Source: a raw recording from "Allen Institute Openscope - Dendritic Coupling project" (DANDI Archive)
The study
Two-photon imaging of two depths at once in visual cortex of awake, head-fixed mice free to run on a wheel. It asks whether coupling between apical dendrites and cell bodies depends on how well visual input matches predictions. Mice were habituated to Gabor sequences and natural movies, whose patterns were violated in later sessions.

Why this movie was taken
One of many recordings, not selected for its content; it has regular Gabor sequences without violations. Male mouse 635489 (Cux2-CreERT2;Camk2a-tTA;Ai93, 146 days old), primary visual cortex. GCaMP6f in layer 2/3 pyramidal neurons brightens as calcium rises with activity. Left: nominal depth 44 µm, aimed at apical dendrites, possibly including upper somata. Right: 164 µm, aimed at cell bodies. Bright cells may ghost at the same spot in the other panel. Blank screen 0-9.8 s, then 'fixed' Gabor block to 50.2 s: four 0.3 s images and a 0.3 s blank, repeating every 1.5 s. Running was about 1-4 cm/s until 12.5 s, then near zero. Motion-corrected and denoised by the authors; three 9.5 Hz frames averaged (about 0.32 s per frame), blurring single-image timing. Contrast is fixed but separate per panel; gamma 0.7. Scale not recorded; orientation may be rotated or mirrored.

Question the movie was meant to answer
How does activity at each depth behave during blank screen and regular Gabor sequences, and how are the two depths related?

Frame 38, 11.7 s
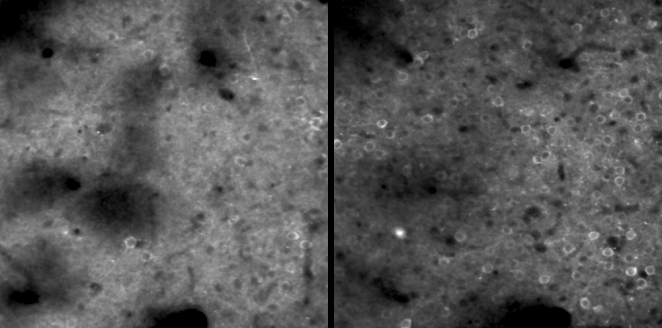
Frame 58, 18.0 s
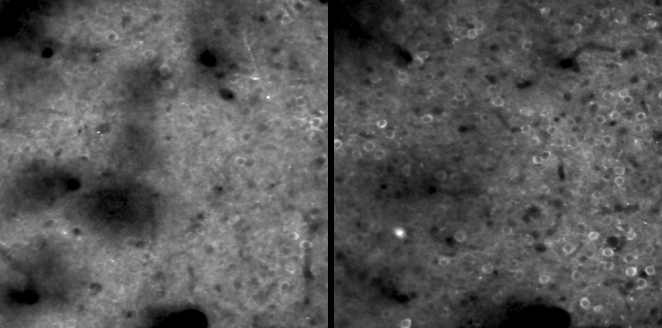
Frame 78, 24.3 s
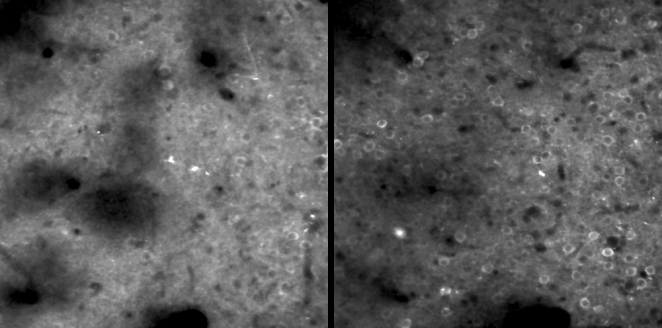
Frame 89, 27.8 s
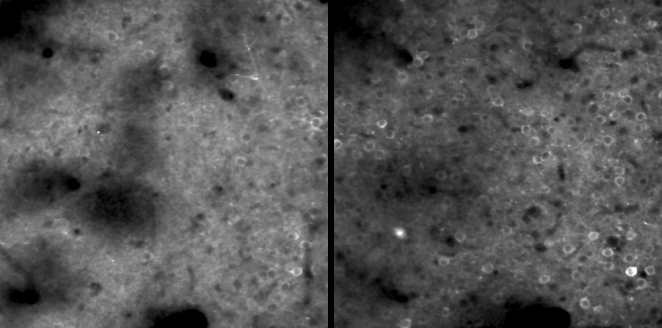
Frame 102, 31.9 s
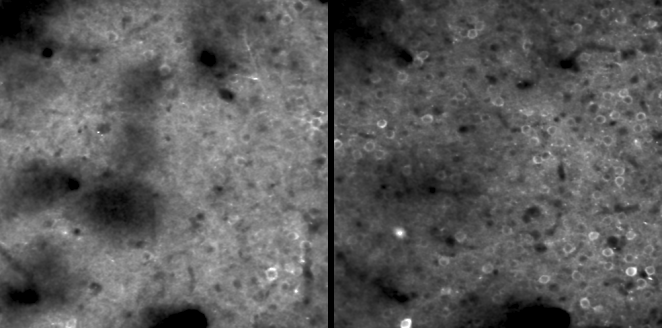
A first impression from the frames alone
A superficial neuron's soma and proximal process seem to activate separately: soma without process, process without soma, then both. Seen: at 0 s and 46.4-47.0 s the soma and its process are bright together. At 11.4 s the soma ring is clearly bright but the process is barely visible or absent. Around 41.3-44.2 s parts of the same process are visible while the soma is absent or only a faint ring, seconds before the soma brightens at 45.8-47.0 s. At 49.9-50.2 s a length of process is still visible over a faint soma. Inference: soma-dendrite coupling in this cell varies from event to event, and local dendritic calcium may precede and outlast somatic firing. Both compartments lie in one plane, so ghosting between planes does not complicate this pair. The notes do not report it, and it bears on the study's central question. Alternatives are a crossing neurite from another cell, a weaker somatic event at 11.4 s that stayed below detection in the process, or slight axial drift that changes which part of the process is in focus.

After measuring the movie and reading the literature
Cell body flashes, its branch sometimes stays dark
In one shallow nerve cell some brief cell-body flashes had almost no matching flash in its visible branch, but this could come from focus or denoising, and the impression that the branch lit up first is not safe because denoising mixes about three seconds of neighbouring frames.

The decisive tests cannot be run here: undenoised frames, an axial-position estimate, a structural stack and the rest of the session are missing. What follows concerns one cell.

The cell is a superficial layer 2/3 soma with a thin process in the same plane. The process is continuous with the soma in event-difference images and lights with it in a later movie of the same field.

SEEN. During the large events at 0 s and 46-48 s both compartments brighten (z about 7-12). At 10-13 s the soma rises by about 440-690 units with the process at 0±20 on the nearest quiet baseline, or +45 to +65 on a later one. By local steps, 4 of 10 somatic peaks have essentially no process step, all within the first 11.4 s. Removing doubtful crescent-shaped events and merging neighbours leaves two soma-only episodes against two coupled ones. Difference slopes agree: 0.013 in frames 21-46 against 0.094 at the end, and no single frame drives this. The deep plane is flat there.

The process does not convincingly act alone at 41-43 s. It leads at 44.8-45.4 s, but inside the reach of the denoiser: pixel fluctuations stay correlated for 20-21 displayed frames in three movies, and isolated events are preceded by a pedestal starting about ten frames early, relatively larger in dim pixels. A model with that window predicts 76 of the 120 units of lead and at least all of the tail. Against this, the lead is 0.55 of the following event, a value reached by only 3 of 28 amplitude-matched regions with shorter events, though common in dimmer sustained ones. Smear is therefore the likely, not the proven, cause.

UNTESTED: why the soma-only episodes occur. Amplitude-dependent back-propagation was my first reading, and it weakened on re-checking: the small peak at frame 139 is coupled while larger ones at frames 9, 34 and 37 are not. The episodes sort by time. The early ones coincide with running, and process contrast drifts while the soma is silent, so a slight focus change or suppression of brief weak signals by the denoiser is the best single account, at about 55%. Stable soma shape, no lateral shift and a steady dendrite elsewhere speak against focus change. True gating of one branch remains possible at about 10%.

The nearest opened paper, PMC6974354, already reports somatic events that fade towards dendrites in V1 layer 5; PMC6821494 reports independent dendritic activity to be rare in layer 2/3. In these denoised movies, soma-dendrite timing within about three seconds should not be read as physiology.

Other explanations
(1) Graded back-propagation: weak or sparse firing invades the thin branch poorly (about 25%). For: brief isolated event in the later movie has ratio 0.045. Against: frame 139, a smaller peak (step 229) than frames 9, 34 or 37 (255-320), is coupled (0.151±0.020), so amplitude alone does not sort the events; episodes sort by time. (2) Genuine event-to-event or state-dependent coupling in this branch (about 10%): fits the split by time, but running, stimulus onset and possible focus change are confounded, n is 2 against 2 episodes. (3) Another source overlying the soma (about 5% for frames 33-44, whose pattern matches the soma; plausible for the crescent events at frames 24 and 79). (4) Deep-plane ghost (under 5%): deep plane flat in frames 34 and 37. For the lead specifically: (5) true local dendritic calcium before somatic firing (about 15%): a residual remains but within about 1.3 sd of quiet-period wander (44 against 33). (6) A crossing neurite adding light at 43-45 s (about 10%): the process is continuous with the soma in difference images and lights with it again 14 days later, but no stack exists.

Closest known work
Nearest: PMC6974354 (passages opened): V1 layer 5 cells; about 40% of somatic events attenuate, in an amplitude- and distance-dependent way, towards the tuft, while almost all tuft events are also in the soma. Same: soma events with little dendrite signal. Differs: layer, distance, 14 neurons rather than one. PMC6821494 (passages opened): L2/3 motor cortex; independent dendritic activity is rare, amplitude modulation left open. PMC8979587 (passages opened): some L2/3 branches lack spike-evoked calcium; a branch property, while here one branch differs between episodes. PMC10860604 (passages opened): earlier OpenScope data without same-cell pairs; PMC10192216 (search result only): its descriptor. PMC10555843 (passages opened): says denoisers that predict a frame from past and future frames are biased for fast signals. Left as new: at most one proximal branch of one L2/3 cell behaving differently between episodes, cause untested.

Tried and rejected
Could the processing have made it? Yes for lead and tail: the denoiser window and 3-frame averaging reach ±3 s. Possibly for soma-only: brief weak signals may be suppressed. The display ceiling clips the largest somatic peaks. The clip is 50 s of about 65 min, so ratios over the session are unknown. Rejected: deep-plane ghost for frames 34 and 37; lateral drift; plain linear scaling (predicts 107, seen 31, at frames 33-38); linear plus denoiser window, which still over-predicts (95 against 31). Withdrawn after re-checking: using frames 9-10 as a coupled match, and amplitude-dependent attenuation as the leading cause. Inconclusive: static-pattern components as a focus gauge, shared by both planes (r 0.97) but of a form that smoothed noise can give; other soma-process pairs, two of three saturated. The DeepInterpolation paper was not found; the denoiser is inferred from its footprint.

